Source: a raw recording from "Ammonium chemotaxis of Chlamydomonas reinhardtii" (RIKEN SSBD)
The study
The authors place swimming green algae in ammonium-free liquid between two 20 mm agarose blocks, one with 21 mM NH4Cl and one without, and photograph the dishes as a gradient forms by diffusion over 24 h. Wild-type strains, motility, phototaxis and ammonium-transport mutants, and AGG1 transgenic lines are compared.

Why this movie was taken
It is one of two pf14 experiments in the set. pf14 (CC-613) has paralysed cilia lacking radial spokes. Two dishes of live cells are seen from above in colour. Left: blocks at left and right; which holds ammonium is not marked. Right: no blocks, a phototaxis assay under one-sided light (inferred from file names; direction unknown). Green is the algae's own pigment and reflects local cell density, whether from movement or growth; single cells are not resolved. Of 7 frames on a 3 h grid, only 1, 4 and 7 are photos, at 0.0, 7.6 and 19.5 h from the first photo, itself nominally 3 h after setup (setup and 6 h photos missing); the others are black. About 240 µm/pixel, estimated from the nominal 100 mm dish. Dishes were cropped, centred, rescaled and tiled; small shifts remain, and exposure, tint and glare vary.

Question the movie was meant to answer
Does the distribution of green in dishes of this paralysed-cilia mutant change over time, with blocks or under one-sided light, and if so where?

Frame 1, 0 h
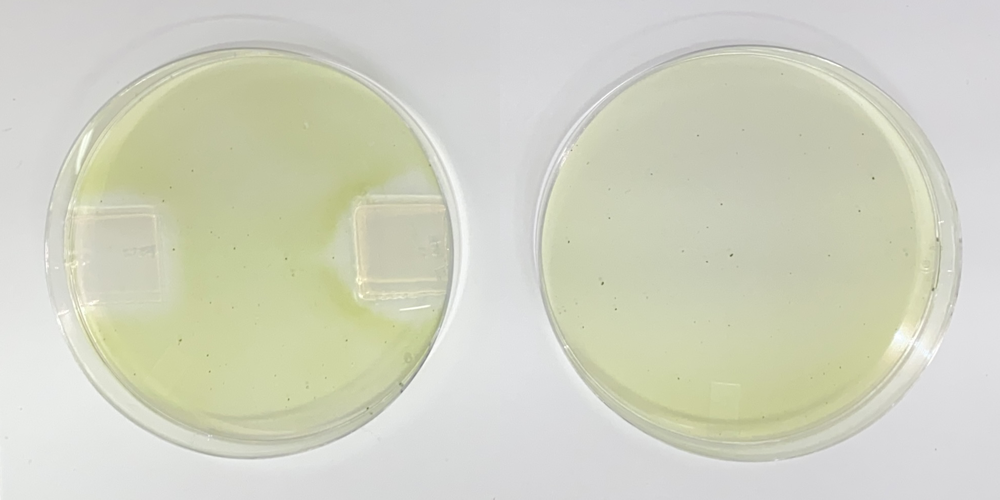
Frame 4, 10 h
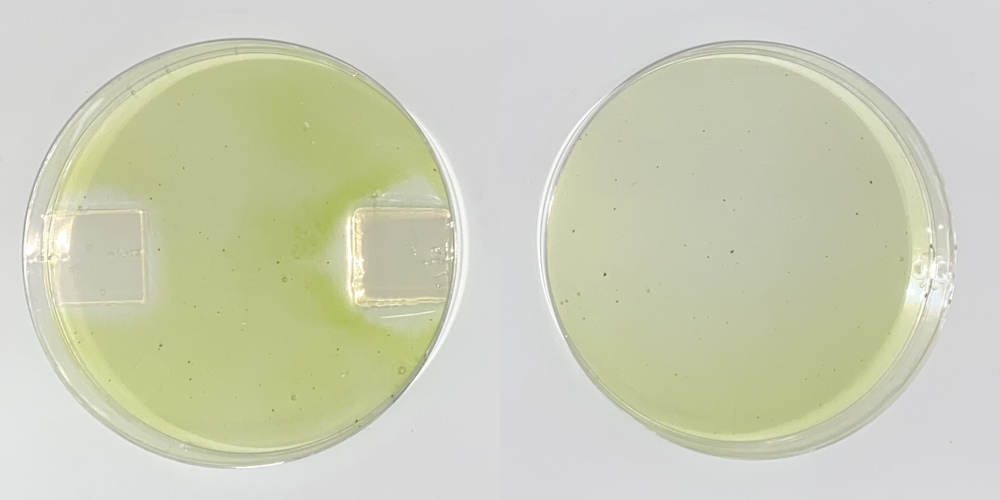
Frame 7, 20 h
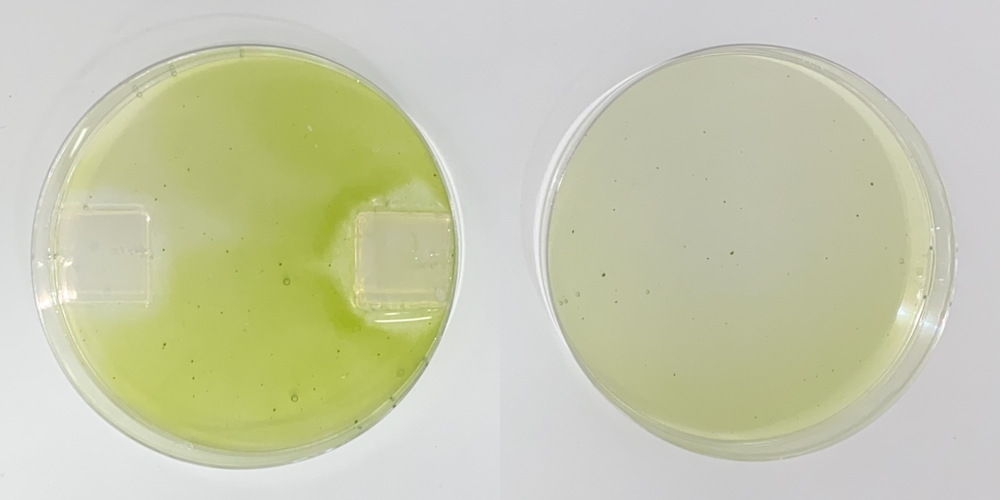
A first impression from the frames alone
A paralysed-cilia population greens in two lobes around the right block, leaving an ungreened tongue along the midline. Seen: in frame 7 dense green fills the sector above the right block and most of the lower half almost to the left block. The upper left and a tongue from the left clearing toward the centre stay close to their earlier green. Established: diffusion from the block face should reach at least as far along the midline as to the sides, and pf14 cannot swim normally. Inference: ammonium probably drives division or chlorophyll synthesis, and slow liquid flow delivers ammonium, loose cells or both in two arms. The green pattern would then record nutrient transport rather than chemotaxis, and similar flow could complicate wild-type dishes. The notes report similar lobes in a second pf14 dish.

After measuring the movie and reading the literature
Nonswimming algae green unevenly around presumed ammonium block
In one dish clearly, and in a second weakly, of five dishes of algae that cannot swim, new green forms a lobe on each side of the presumed ammonium block with a paler tongue between; simple diffusion models did not give this shape, but liquid flow, the likeliest alternative, was not measured.

The decisive tests are missing: no ammonium map, dye or bead record, and no dish with two ammonium-free blocks. A simple steady-outflow model that I ran also failed to make a tongue. What follows is therefore a pattern with a probable, unproven cause.

Cells that cannot swim still redraw the green in these dishes, mainly by becoming greener in place. In the main movie the block dish rises from 0.100 to 0.247 in pigment index while the no-block dish rises from 0.067 to 0.081; all five block dishes gain 2.5-3.5-fold. Greening is on the right-block side, so I infer the ammonium is there.

The two-lobed form is narrower than reported. A deep tongue on the axis occurs in one of five dishes, the second pf14 dish: gain 0.31-0.35, 0.08-0.09 and 0.25-0.26 at 20 mm. In the main movie the tongue is shallow, about 5 mm above the axis and clear only beyond about 22 mm; the axis itself is no paler than the mean of the sides. One pf18 dish has a weak dip, and two have one dominant lobe.

The argument about diffusion holds for the clear case. Plain diffusion peaks on the axis. With uptake, growth feedback and the measured cells, none of 26 usable settings exceeded a side-to-axis ratio of 1.13, against 5.6 observed from 6 h. Pigment there was nearly even at 6 h, so missing cells do not explain it. The pf18 dip, by contrast, needs little beyond uneven cells.

Flow is the best remaining account, at about 55%. Clearings around both blocks by about 3 h show that something moves non-swimming cells, without being specific to ammonium. Handling or tilt would serve as well as a flow set up by the blocks. The source paper's dye coefficient, about 32 times the value it cites, fits flow, but a later device described as flow-free also gave a high value, so it does not decide.

Photos from above sum the depth and cannot show layered flow, but the tongue is visible in single raw photos, so cropping or averaging did not create it.

In the passages I read, PMC10319813 reports pf14 as an index not above 2 and does not discuss the shape; Fig. 1A may show it. Left as new are the shape and its mismatch with simple diffusion in one dish. Consequences for wild-type dishes are untested.

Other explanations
1. Pure diffusion plus growth (about 7% for the second pf14 dish; higher for pf18). Test: model against profile, came out against it.
2. Diffusion, uptake and uneven cells (about 20%). For: in pf18 11_22 the modelled 15 mm profile is 0.72 / 0.73 / 1.07 at -12/0/+12 mm and the observed 0.18 / 0.14 / 0.31, so that dip needs little more. Against: 0 of 26 and 0 of 19 settings exceeded side/axis 1.5. Main-dish scan fits less conclusively because its tongue is off axis.
3. One-time smear of ammonium by placing blocks or moving the dish, or a tilt (about 25%; a form of bulk flow but an artefact of handling). For: variable form, slanting pf18 fronts, larger lower lobe, lower-edge green in a no-block dish. Not testable here.
4. Cells rather than nutrient moved by flow. Makes the early rims and clearings; cannot make the net gain.
5. Residual pf14 motility or chemotaxis (under 5%). The paper treats pf14 and pf18 as non-responders. Not tested in pixels, since single cells are not resolved.
6. Exposure, glare or registration (under 3%). No-block gain only 0.015 in the same photos; shape seen in raw photos.

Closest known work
Nearest: PMC10319813, opened in passages: same assay and strains, probably the same dishes. Same: weak pf14 index, cell doubling with ammonium. Left as new: the shape of the greening, and that simple diffusion models do not give it in the second pf14 dish.
PMC11621555, opened in passages: lane assay described as flow-free; pf18 has a reduced response; dye coefficient 7.497e-5 cm2/s. No lobes or convection in what I read.
PMC9573581, abstract opening only: hidden convection inflates apparent diffusion in NMR; same principle, other system.
PMC11924236, abstract opening only: added solute drives buoyant flow; no algae.
PMC11962504, abstract opening only: non-motile Chlamydomonas with bacteria under a light shaft; other cause.
Nine searches, open PubMed Central titles and abstracts only.

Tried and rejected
- Tongue on the midline of the main movie: rejected, about 5 mm above it.
- Tongue as a strip of fewer cells: rejected for the second pf14 dish by 6 h pigment.
- Diffusion with uptake, growth feedback, measured cells, D 0.5e-5 to 1.5e-4 cm2/s and uptake 0.01 to 0.3 mM/h: no tongue like the second pf14 dish.
- Steady outflow from both blocks modelled as added dispersion, two strengths and two uptake rates: side/axis at most 0.99 (second pf14) and 0.66 (main), so this form of the flow idea failed. Asymmetric or transient flow was not modelled.
- Dye coefficient as proof of flow: withdrawn, since the lane device also gives a high value.
- pf18 11_22 standing front as proof of flow: withdrawn, uptake could stall it.
- Red-minus-green index: too weak (0.008 to 0.017 in the main block dish).
- Rough source/sink grey ratio (1.4-2.0): my own regions, not comparable with the published index.
- Searches for convection in dish chemotaxis assays: no direct match.

